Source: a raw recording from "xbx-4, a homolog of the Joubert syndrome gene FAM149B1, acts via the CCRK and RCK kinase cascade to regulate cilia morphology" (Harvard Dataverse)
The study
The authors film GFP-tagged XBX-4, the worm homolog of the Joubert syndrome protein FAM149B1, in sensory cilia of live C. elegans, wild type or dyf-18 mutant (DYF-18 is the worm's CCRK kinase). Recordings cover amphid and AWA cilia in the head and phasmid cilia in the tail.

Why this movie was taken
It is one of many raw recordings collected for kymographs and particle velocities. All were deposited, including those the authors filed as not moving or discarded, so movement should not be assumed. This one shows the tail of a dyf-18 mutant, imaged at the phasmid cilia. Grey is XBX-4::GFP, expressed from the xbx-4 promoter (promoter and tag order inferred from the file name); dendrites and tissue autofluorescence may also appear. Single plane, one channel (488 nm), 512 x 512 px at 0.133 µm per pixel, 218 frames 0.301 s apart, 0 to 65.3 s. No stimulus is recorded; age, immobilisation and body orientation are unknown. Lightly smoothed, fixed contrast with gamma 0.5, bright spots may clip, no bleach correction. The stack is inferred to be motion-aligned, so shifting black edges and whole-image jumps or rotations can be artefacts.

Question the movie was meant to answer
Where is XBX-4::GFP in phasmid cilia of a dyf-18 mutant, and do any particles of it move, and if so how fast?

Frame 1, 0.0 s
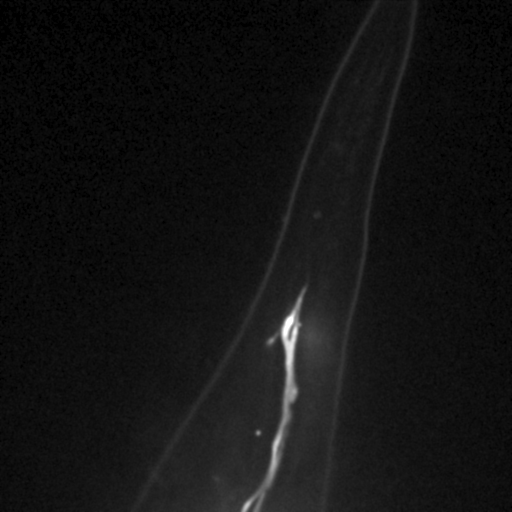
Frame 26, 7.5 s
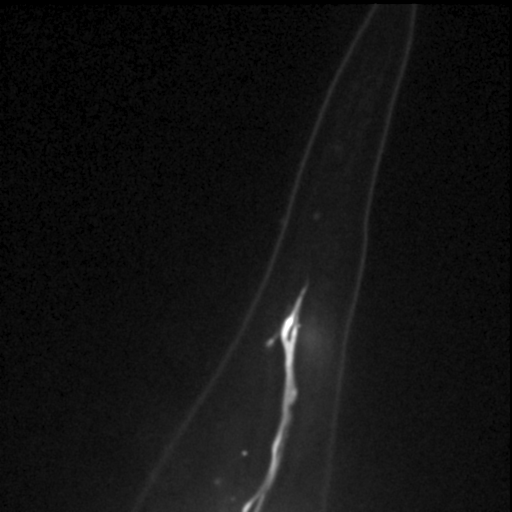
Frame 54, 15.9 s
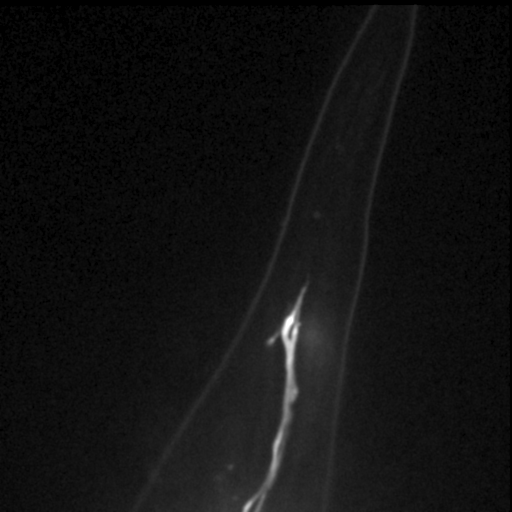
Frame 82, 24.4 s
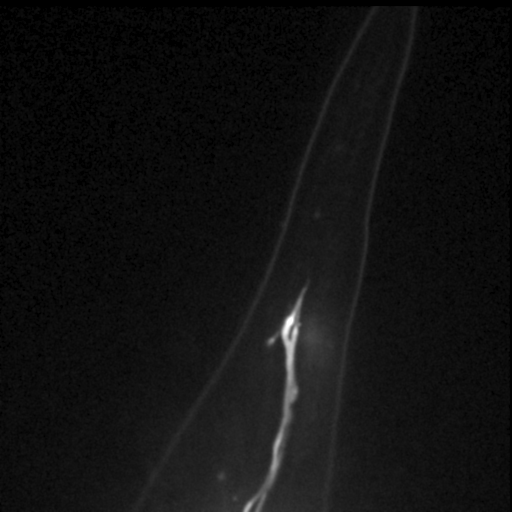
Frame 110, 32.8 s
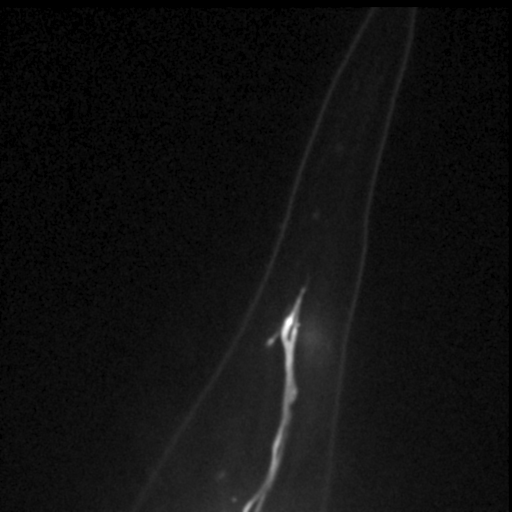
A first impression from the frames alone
XBX-4 keeps moving outward at slow speed far along the dyf-18 cilium. The frame-by-frame notes follow faint XBX-4 packets outward at about 0.2 to 0.5 µm/s. Some reach 5 to 6 µm, as at 34.6 to 36 s and 44 to 47 s. The contact sheets are too sparse to show these tracks independently. In wild type, slow kinesin-II speed near the ciliary base normally gives way to faster OSM-3-driven movement further out, so a transition-zone match alone does not explain slow packets this far along. Loss of the related kinase DYF-5 has been reported to let kinesin-II into distal segments and to uncouple the two motors. A similar defect without DYF-18 is therefore a plausible guess, but no motor is marked and a wild-type recording of XBX-4 in the same study overlaps at about 0.4 µm/s. Brief coupling of XBX-4 to trains with frequent detachment would also look slow.

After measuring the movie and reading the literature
XBX-4 crawls slowly outward along mutant cilium
In one worm lacking the kinase DYF-18, faint packets of the ciliary protein XBX-4 creep outward at about 0.3 to 0.5 µm/s for some 5 µm, but this far-reaching slow movement was measured in only 1 of 4 mutant movies and the one usable wild-type cilium starts at the same speed, so a mutant-specific motor defect is not shown.

First, what is missing. No motor, transport protein or transition zone is marked, the source paper could not be opened, and only one wild-type cilium is usable. The idea that slow kinesin-II travels too far without DYF-18 is therefore untested.

Phasmid neurons send a cilium from a bright dendritic ending towards the tail tip. In this movie, kymographs show diagonal outward streaks that begin at that ending and are missing from the dendrite. Correlating points 0.93 µm apart gives 0.52 µm/s near the base, 0.44 in the middle and 0.34 at 3.6 to 5.1 µm, each above all time-shifted nulls. A displaced path shows no directed movement, and leaving out my registration gives similar speeds. The brightest packet covers 6.6 µm in about 15 s, and both events named by the reader are found.

One part is not confirmed. Beyond about 5 µm the packets seem to quicken to 0.6-0.8 µm/s, with a wide uncertainty. This is one of the outcomes that the reader said would refute the idea. Short excerpts are less consistent: the outer zones peak at negative lags in the first half unless lags are restricted, and the last 36 frames alone do not repeat the profile. Faint fast particles would be missed here.

Could processing produce it? The image is a single plane, not a projection, and the tracks survive without my registration, although the deposited stack itself was aligned. But each speed averages many packets over 1.5 µm, two cilia overlap beyond about 3 µm, and tilt out of the plane is unknown. These could shape the speed profile, though not create the tracks.

Across the set, slow outward movement appears in 2 of 4 dyf-18 movies and passes the null beyond 3.6 µm in 1 of 4. Movie 151 is slower, about 0.2 µm/s; 177 shows none; 170 hints at fast movement, 1.2-1.6 µm/s, near the tip. One of two wild-type movies is usable: 0.52 µm/s near the base and about 0.62 at 3.6 to 5.1 µm, with a wide interval, and nothing reliable beyond.

The best account is XBX-4 riding slow outward transport at least intermittently. Delayed handover, slowed OSM-3, hopping on and off trains, and animal-to-animal variation all remain. The nearest paper that I opened reports position-resolved motor speeds in wild-type phasmid cilia and says kinesin-II looks slow because it detaches and re-attaches. The deposit says XBX-4 velocities were quantified in this mutant, and titles of earlier work link these kinases to kinesin-2 motility. What is left is one speed profile in one animal.

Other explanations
1. XBX-4 detaches from and re-joins trains, lowering its apparent speed in either genotype (about 30%). For: reported for kinesin-II in phasmid cilia; wild-type XBX-4 is also slow, 0.5-0.7 µm/s. Against: the brightest packet keeps a ridge for over 6 µm. Not excluded.

2. OSM-3 or the whole train is slowed without DYF-18, with no wrong entry of kinesin-II (about 20%). For: titles of earlier papers say DYF-5 loss slows kinesin-2 and MAK and CCRK regulate kinesin-2 motility (titles only). Against: no motor marker; wild-type inner speed is equal.

3. Ordinary handover with the base misplaced, or animal-to-animal differences in health or temperature (about 25%). For: speed appears to rise near the tip; dyf-18 movies disagree widely (0.5, 0.2, none, possibly above 1 µm/s). Against: the slow zone seems long.

4. Geometry and averaging: two cilia overlap beyond about 3 µm and may tilt out of the plane, so the 3.6-5.1 µm dip and the rise after it may be partly a mixture or foreshortening. It could distort the profile, not create the tracks. Not excluded.

5. Alignment, whole-image motion or noise as the source of the tracks (below 3%). Against: unregistered, displaced-path and time-shift controls.

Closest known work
Nearest that I opened: PMC11043347 (passages). Wild-type phasmid cilia; kinesin-II rises from about 0.1 to 0.35 µm/s across the transition zone and speeds up after about 1 µm; its apparent speed is lowered by detachment. Same cilia and position-resolved speed; no XBX-4, no dyf-18. What is left as new: one position-resolved speed profile of XBX-4 in one dyf-18 animal.

Not opened, probably nearer:
- PMC8692433 (source; tried): velocities of the same protein, mutant and cilia, per the record.
- Yi, Xie and Ou 2018, Traffic (no PMC id found; title in the reference list of PMC9391949; search failed): by title, MAK and CCRK kinases regulate kinesin-2 motility in worm neuronal cilia.
- PMC1855366 (Burghoorn 2007; tried; title): DYF-5 loss affects docking and undocking of kinesin-2 motors and reduces their speed.

Also opened:
- PMC9391949 (passages): dyf-18 and dyf-5 loss elongates cilia; no velocities in the passages read.
- PMC11217292 (passages): dyf-5 mutations suppress an overactive OSM-3; slow kinesin-II-driven motility in middle segments when OSM-3 is inactive. No XBX-4.
- PMC3555793: mammalian MAK, MRK and MOK; IFT about 0.4 µm/s.
- PMC13126320 (passages): xbx-4 behaviour; no transport in the passages read.

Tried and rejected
Shear-score speeds: blur pulled weak cilia to the fastest allowed speed, so only well-separated-lag correlation was trusted. Automatic path tracing: staircase paths jumping between tracks; discarded. Guided tracks: two of six used; others hopped between ridges.

Injected-packet test: in the main movie, 20% packets at 0.45 µm/s are recovered 10/10, but 10% packets only 1/10, and at 1.2 µm/s 20% packets 5/10 and 10% packets 0/10. Faint fast particles would therefore be missed and absence of fast movement is not established. In 170 and 177, 10% slow packets are recovered 10/10 and 9/10, so slow movement that strong would have been seen. Movie 223 is recovered easily even at 5%, which I do not take as real sensitivity because the cilium is out of focus; its short-lag correlation (0.3 s at 0.6-2.1 µm) is not read as movement.

A formal wild-type against mutant comparison was not attempted: one usable wild-type cilium.

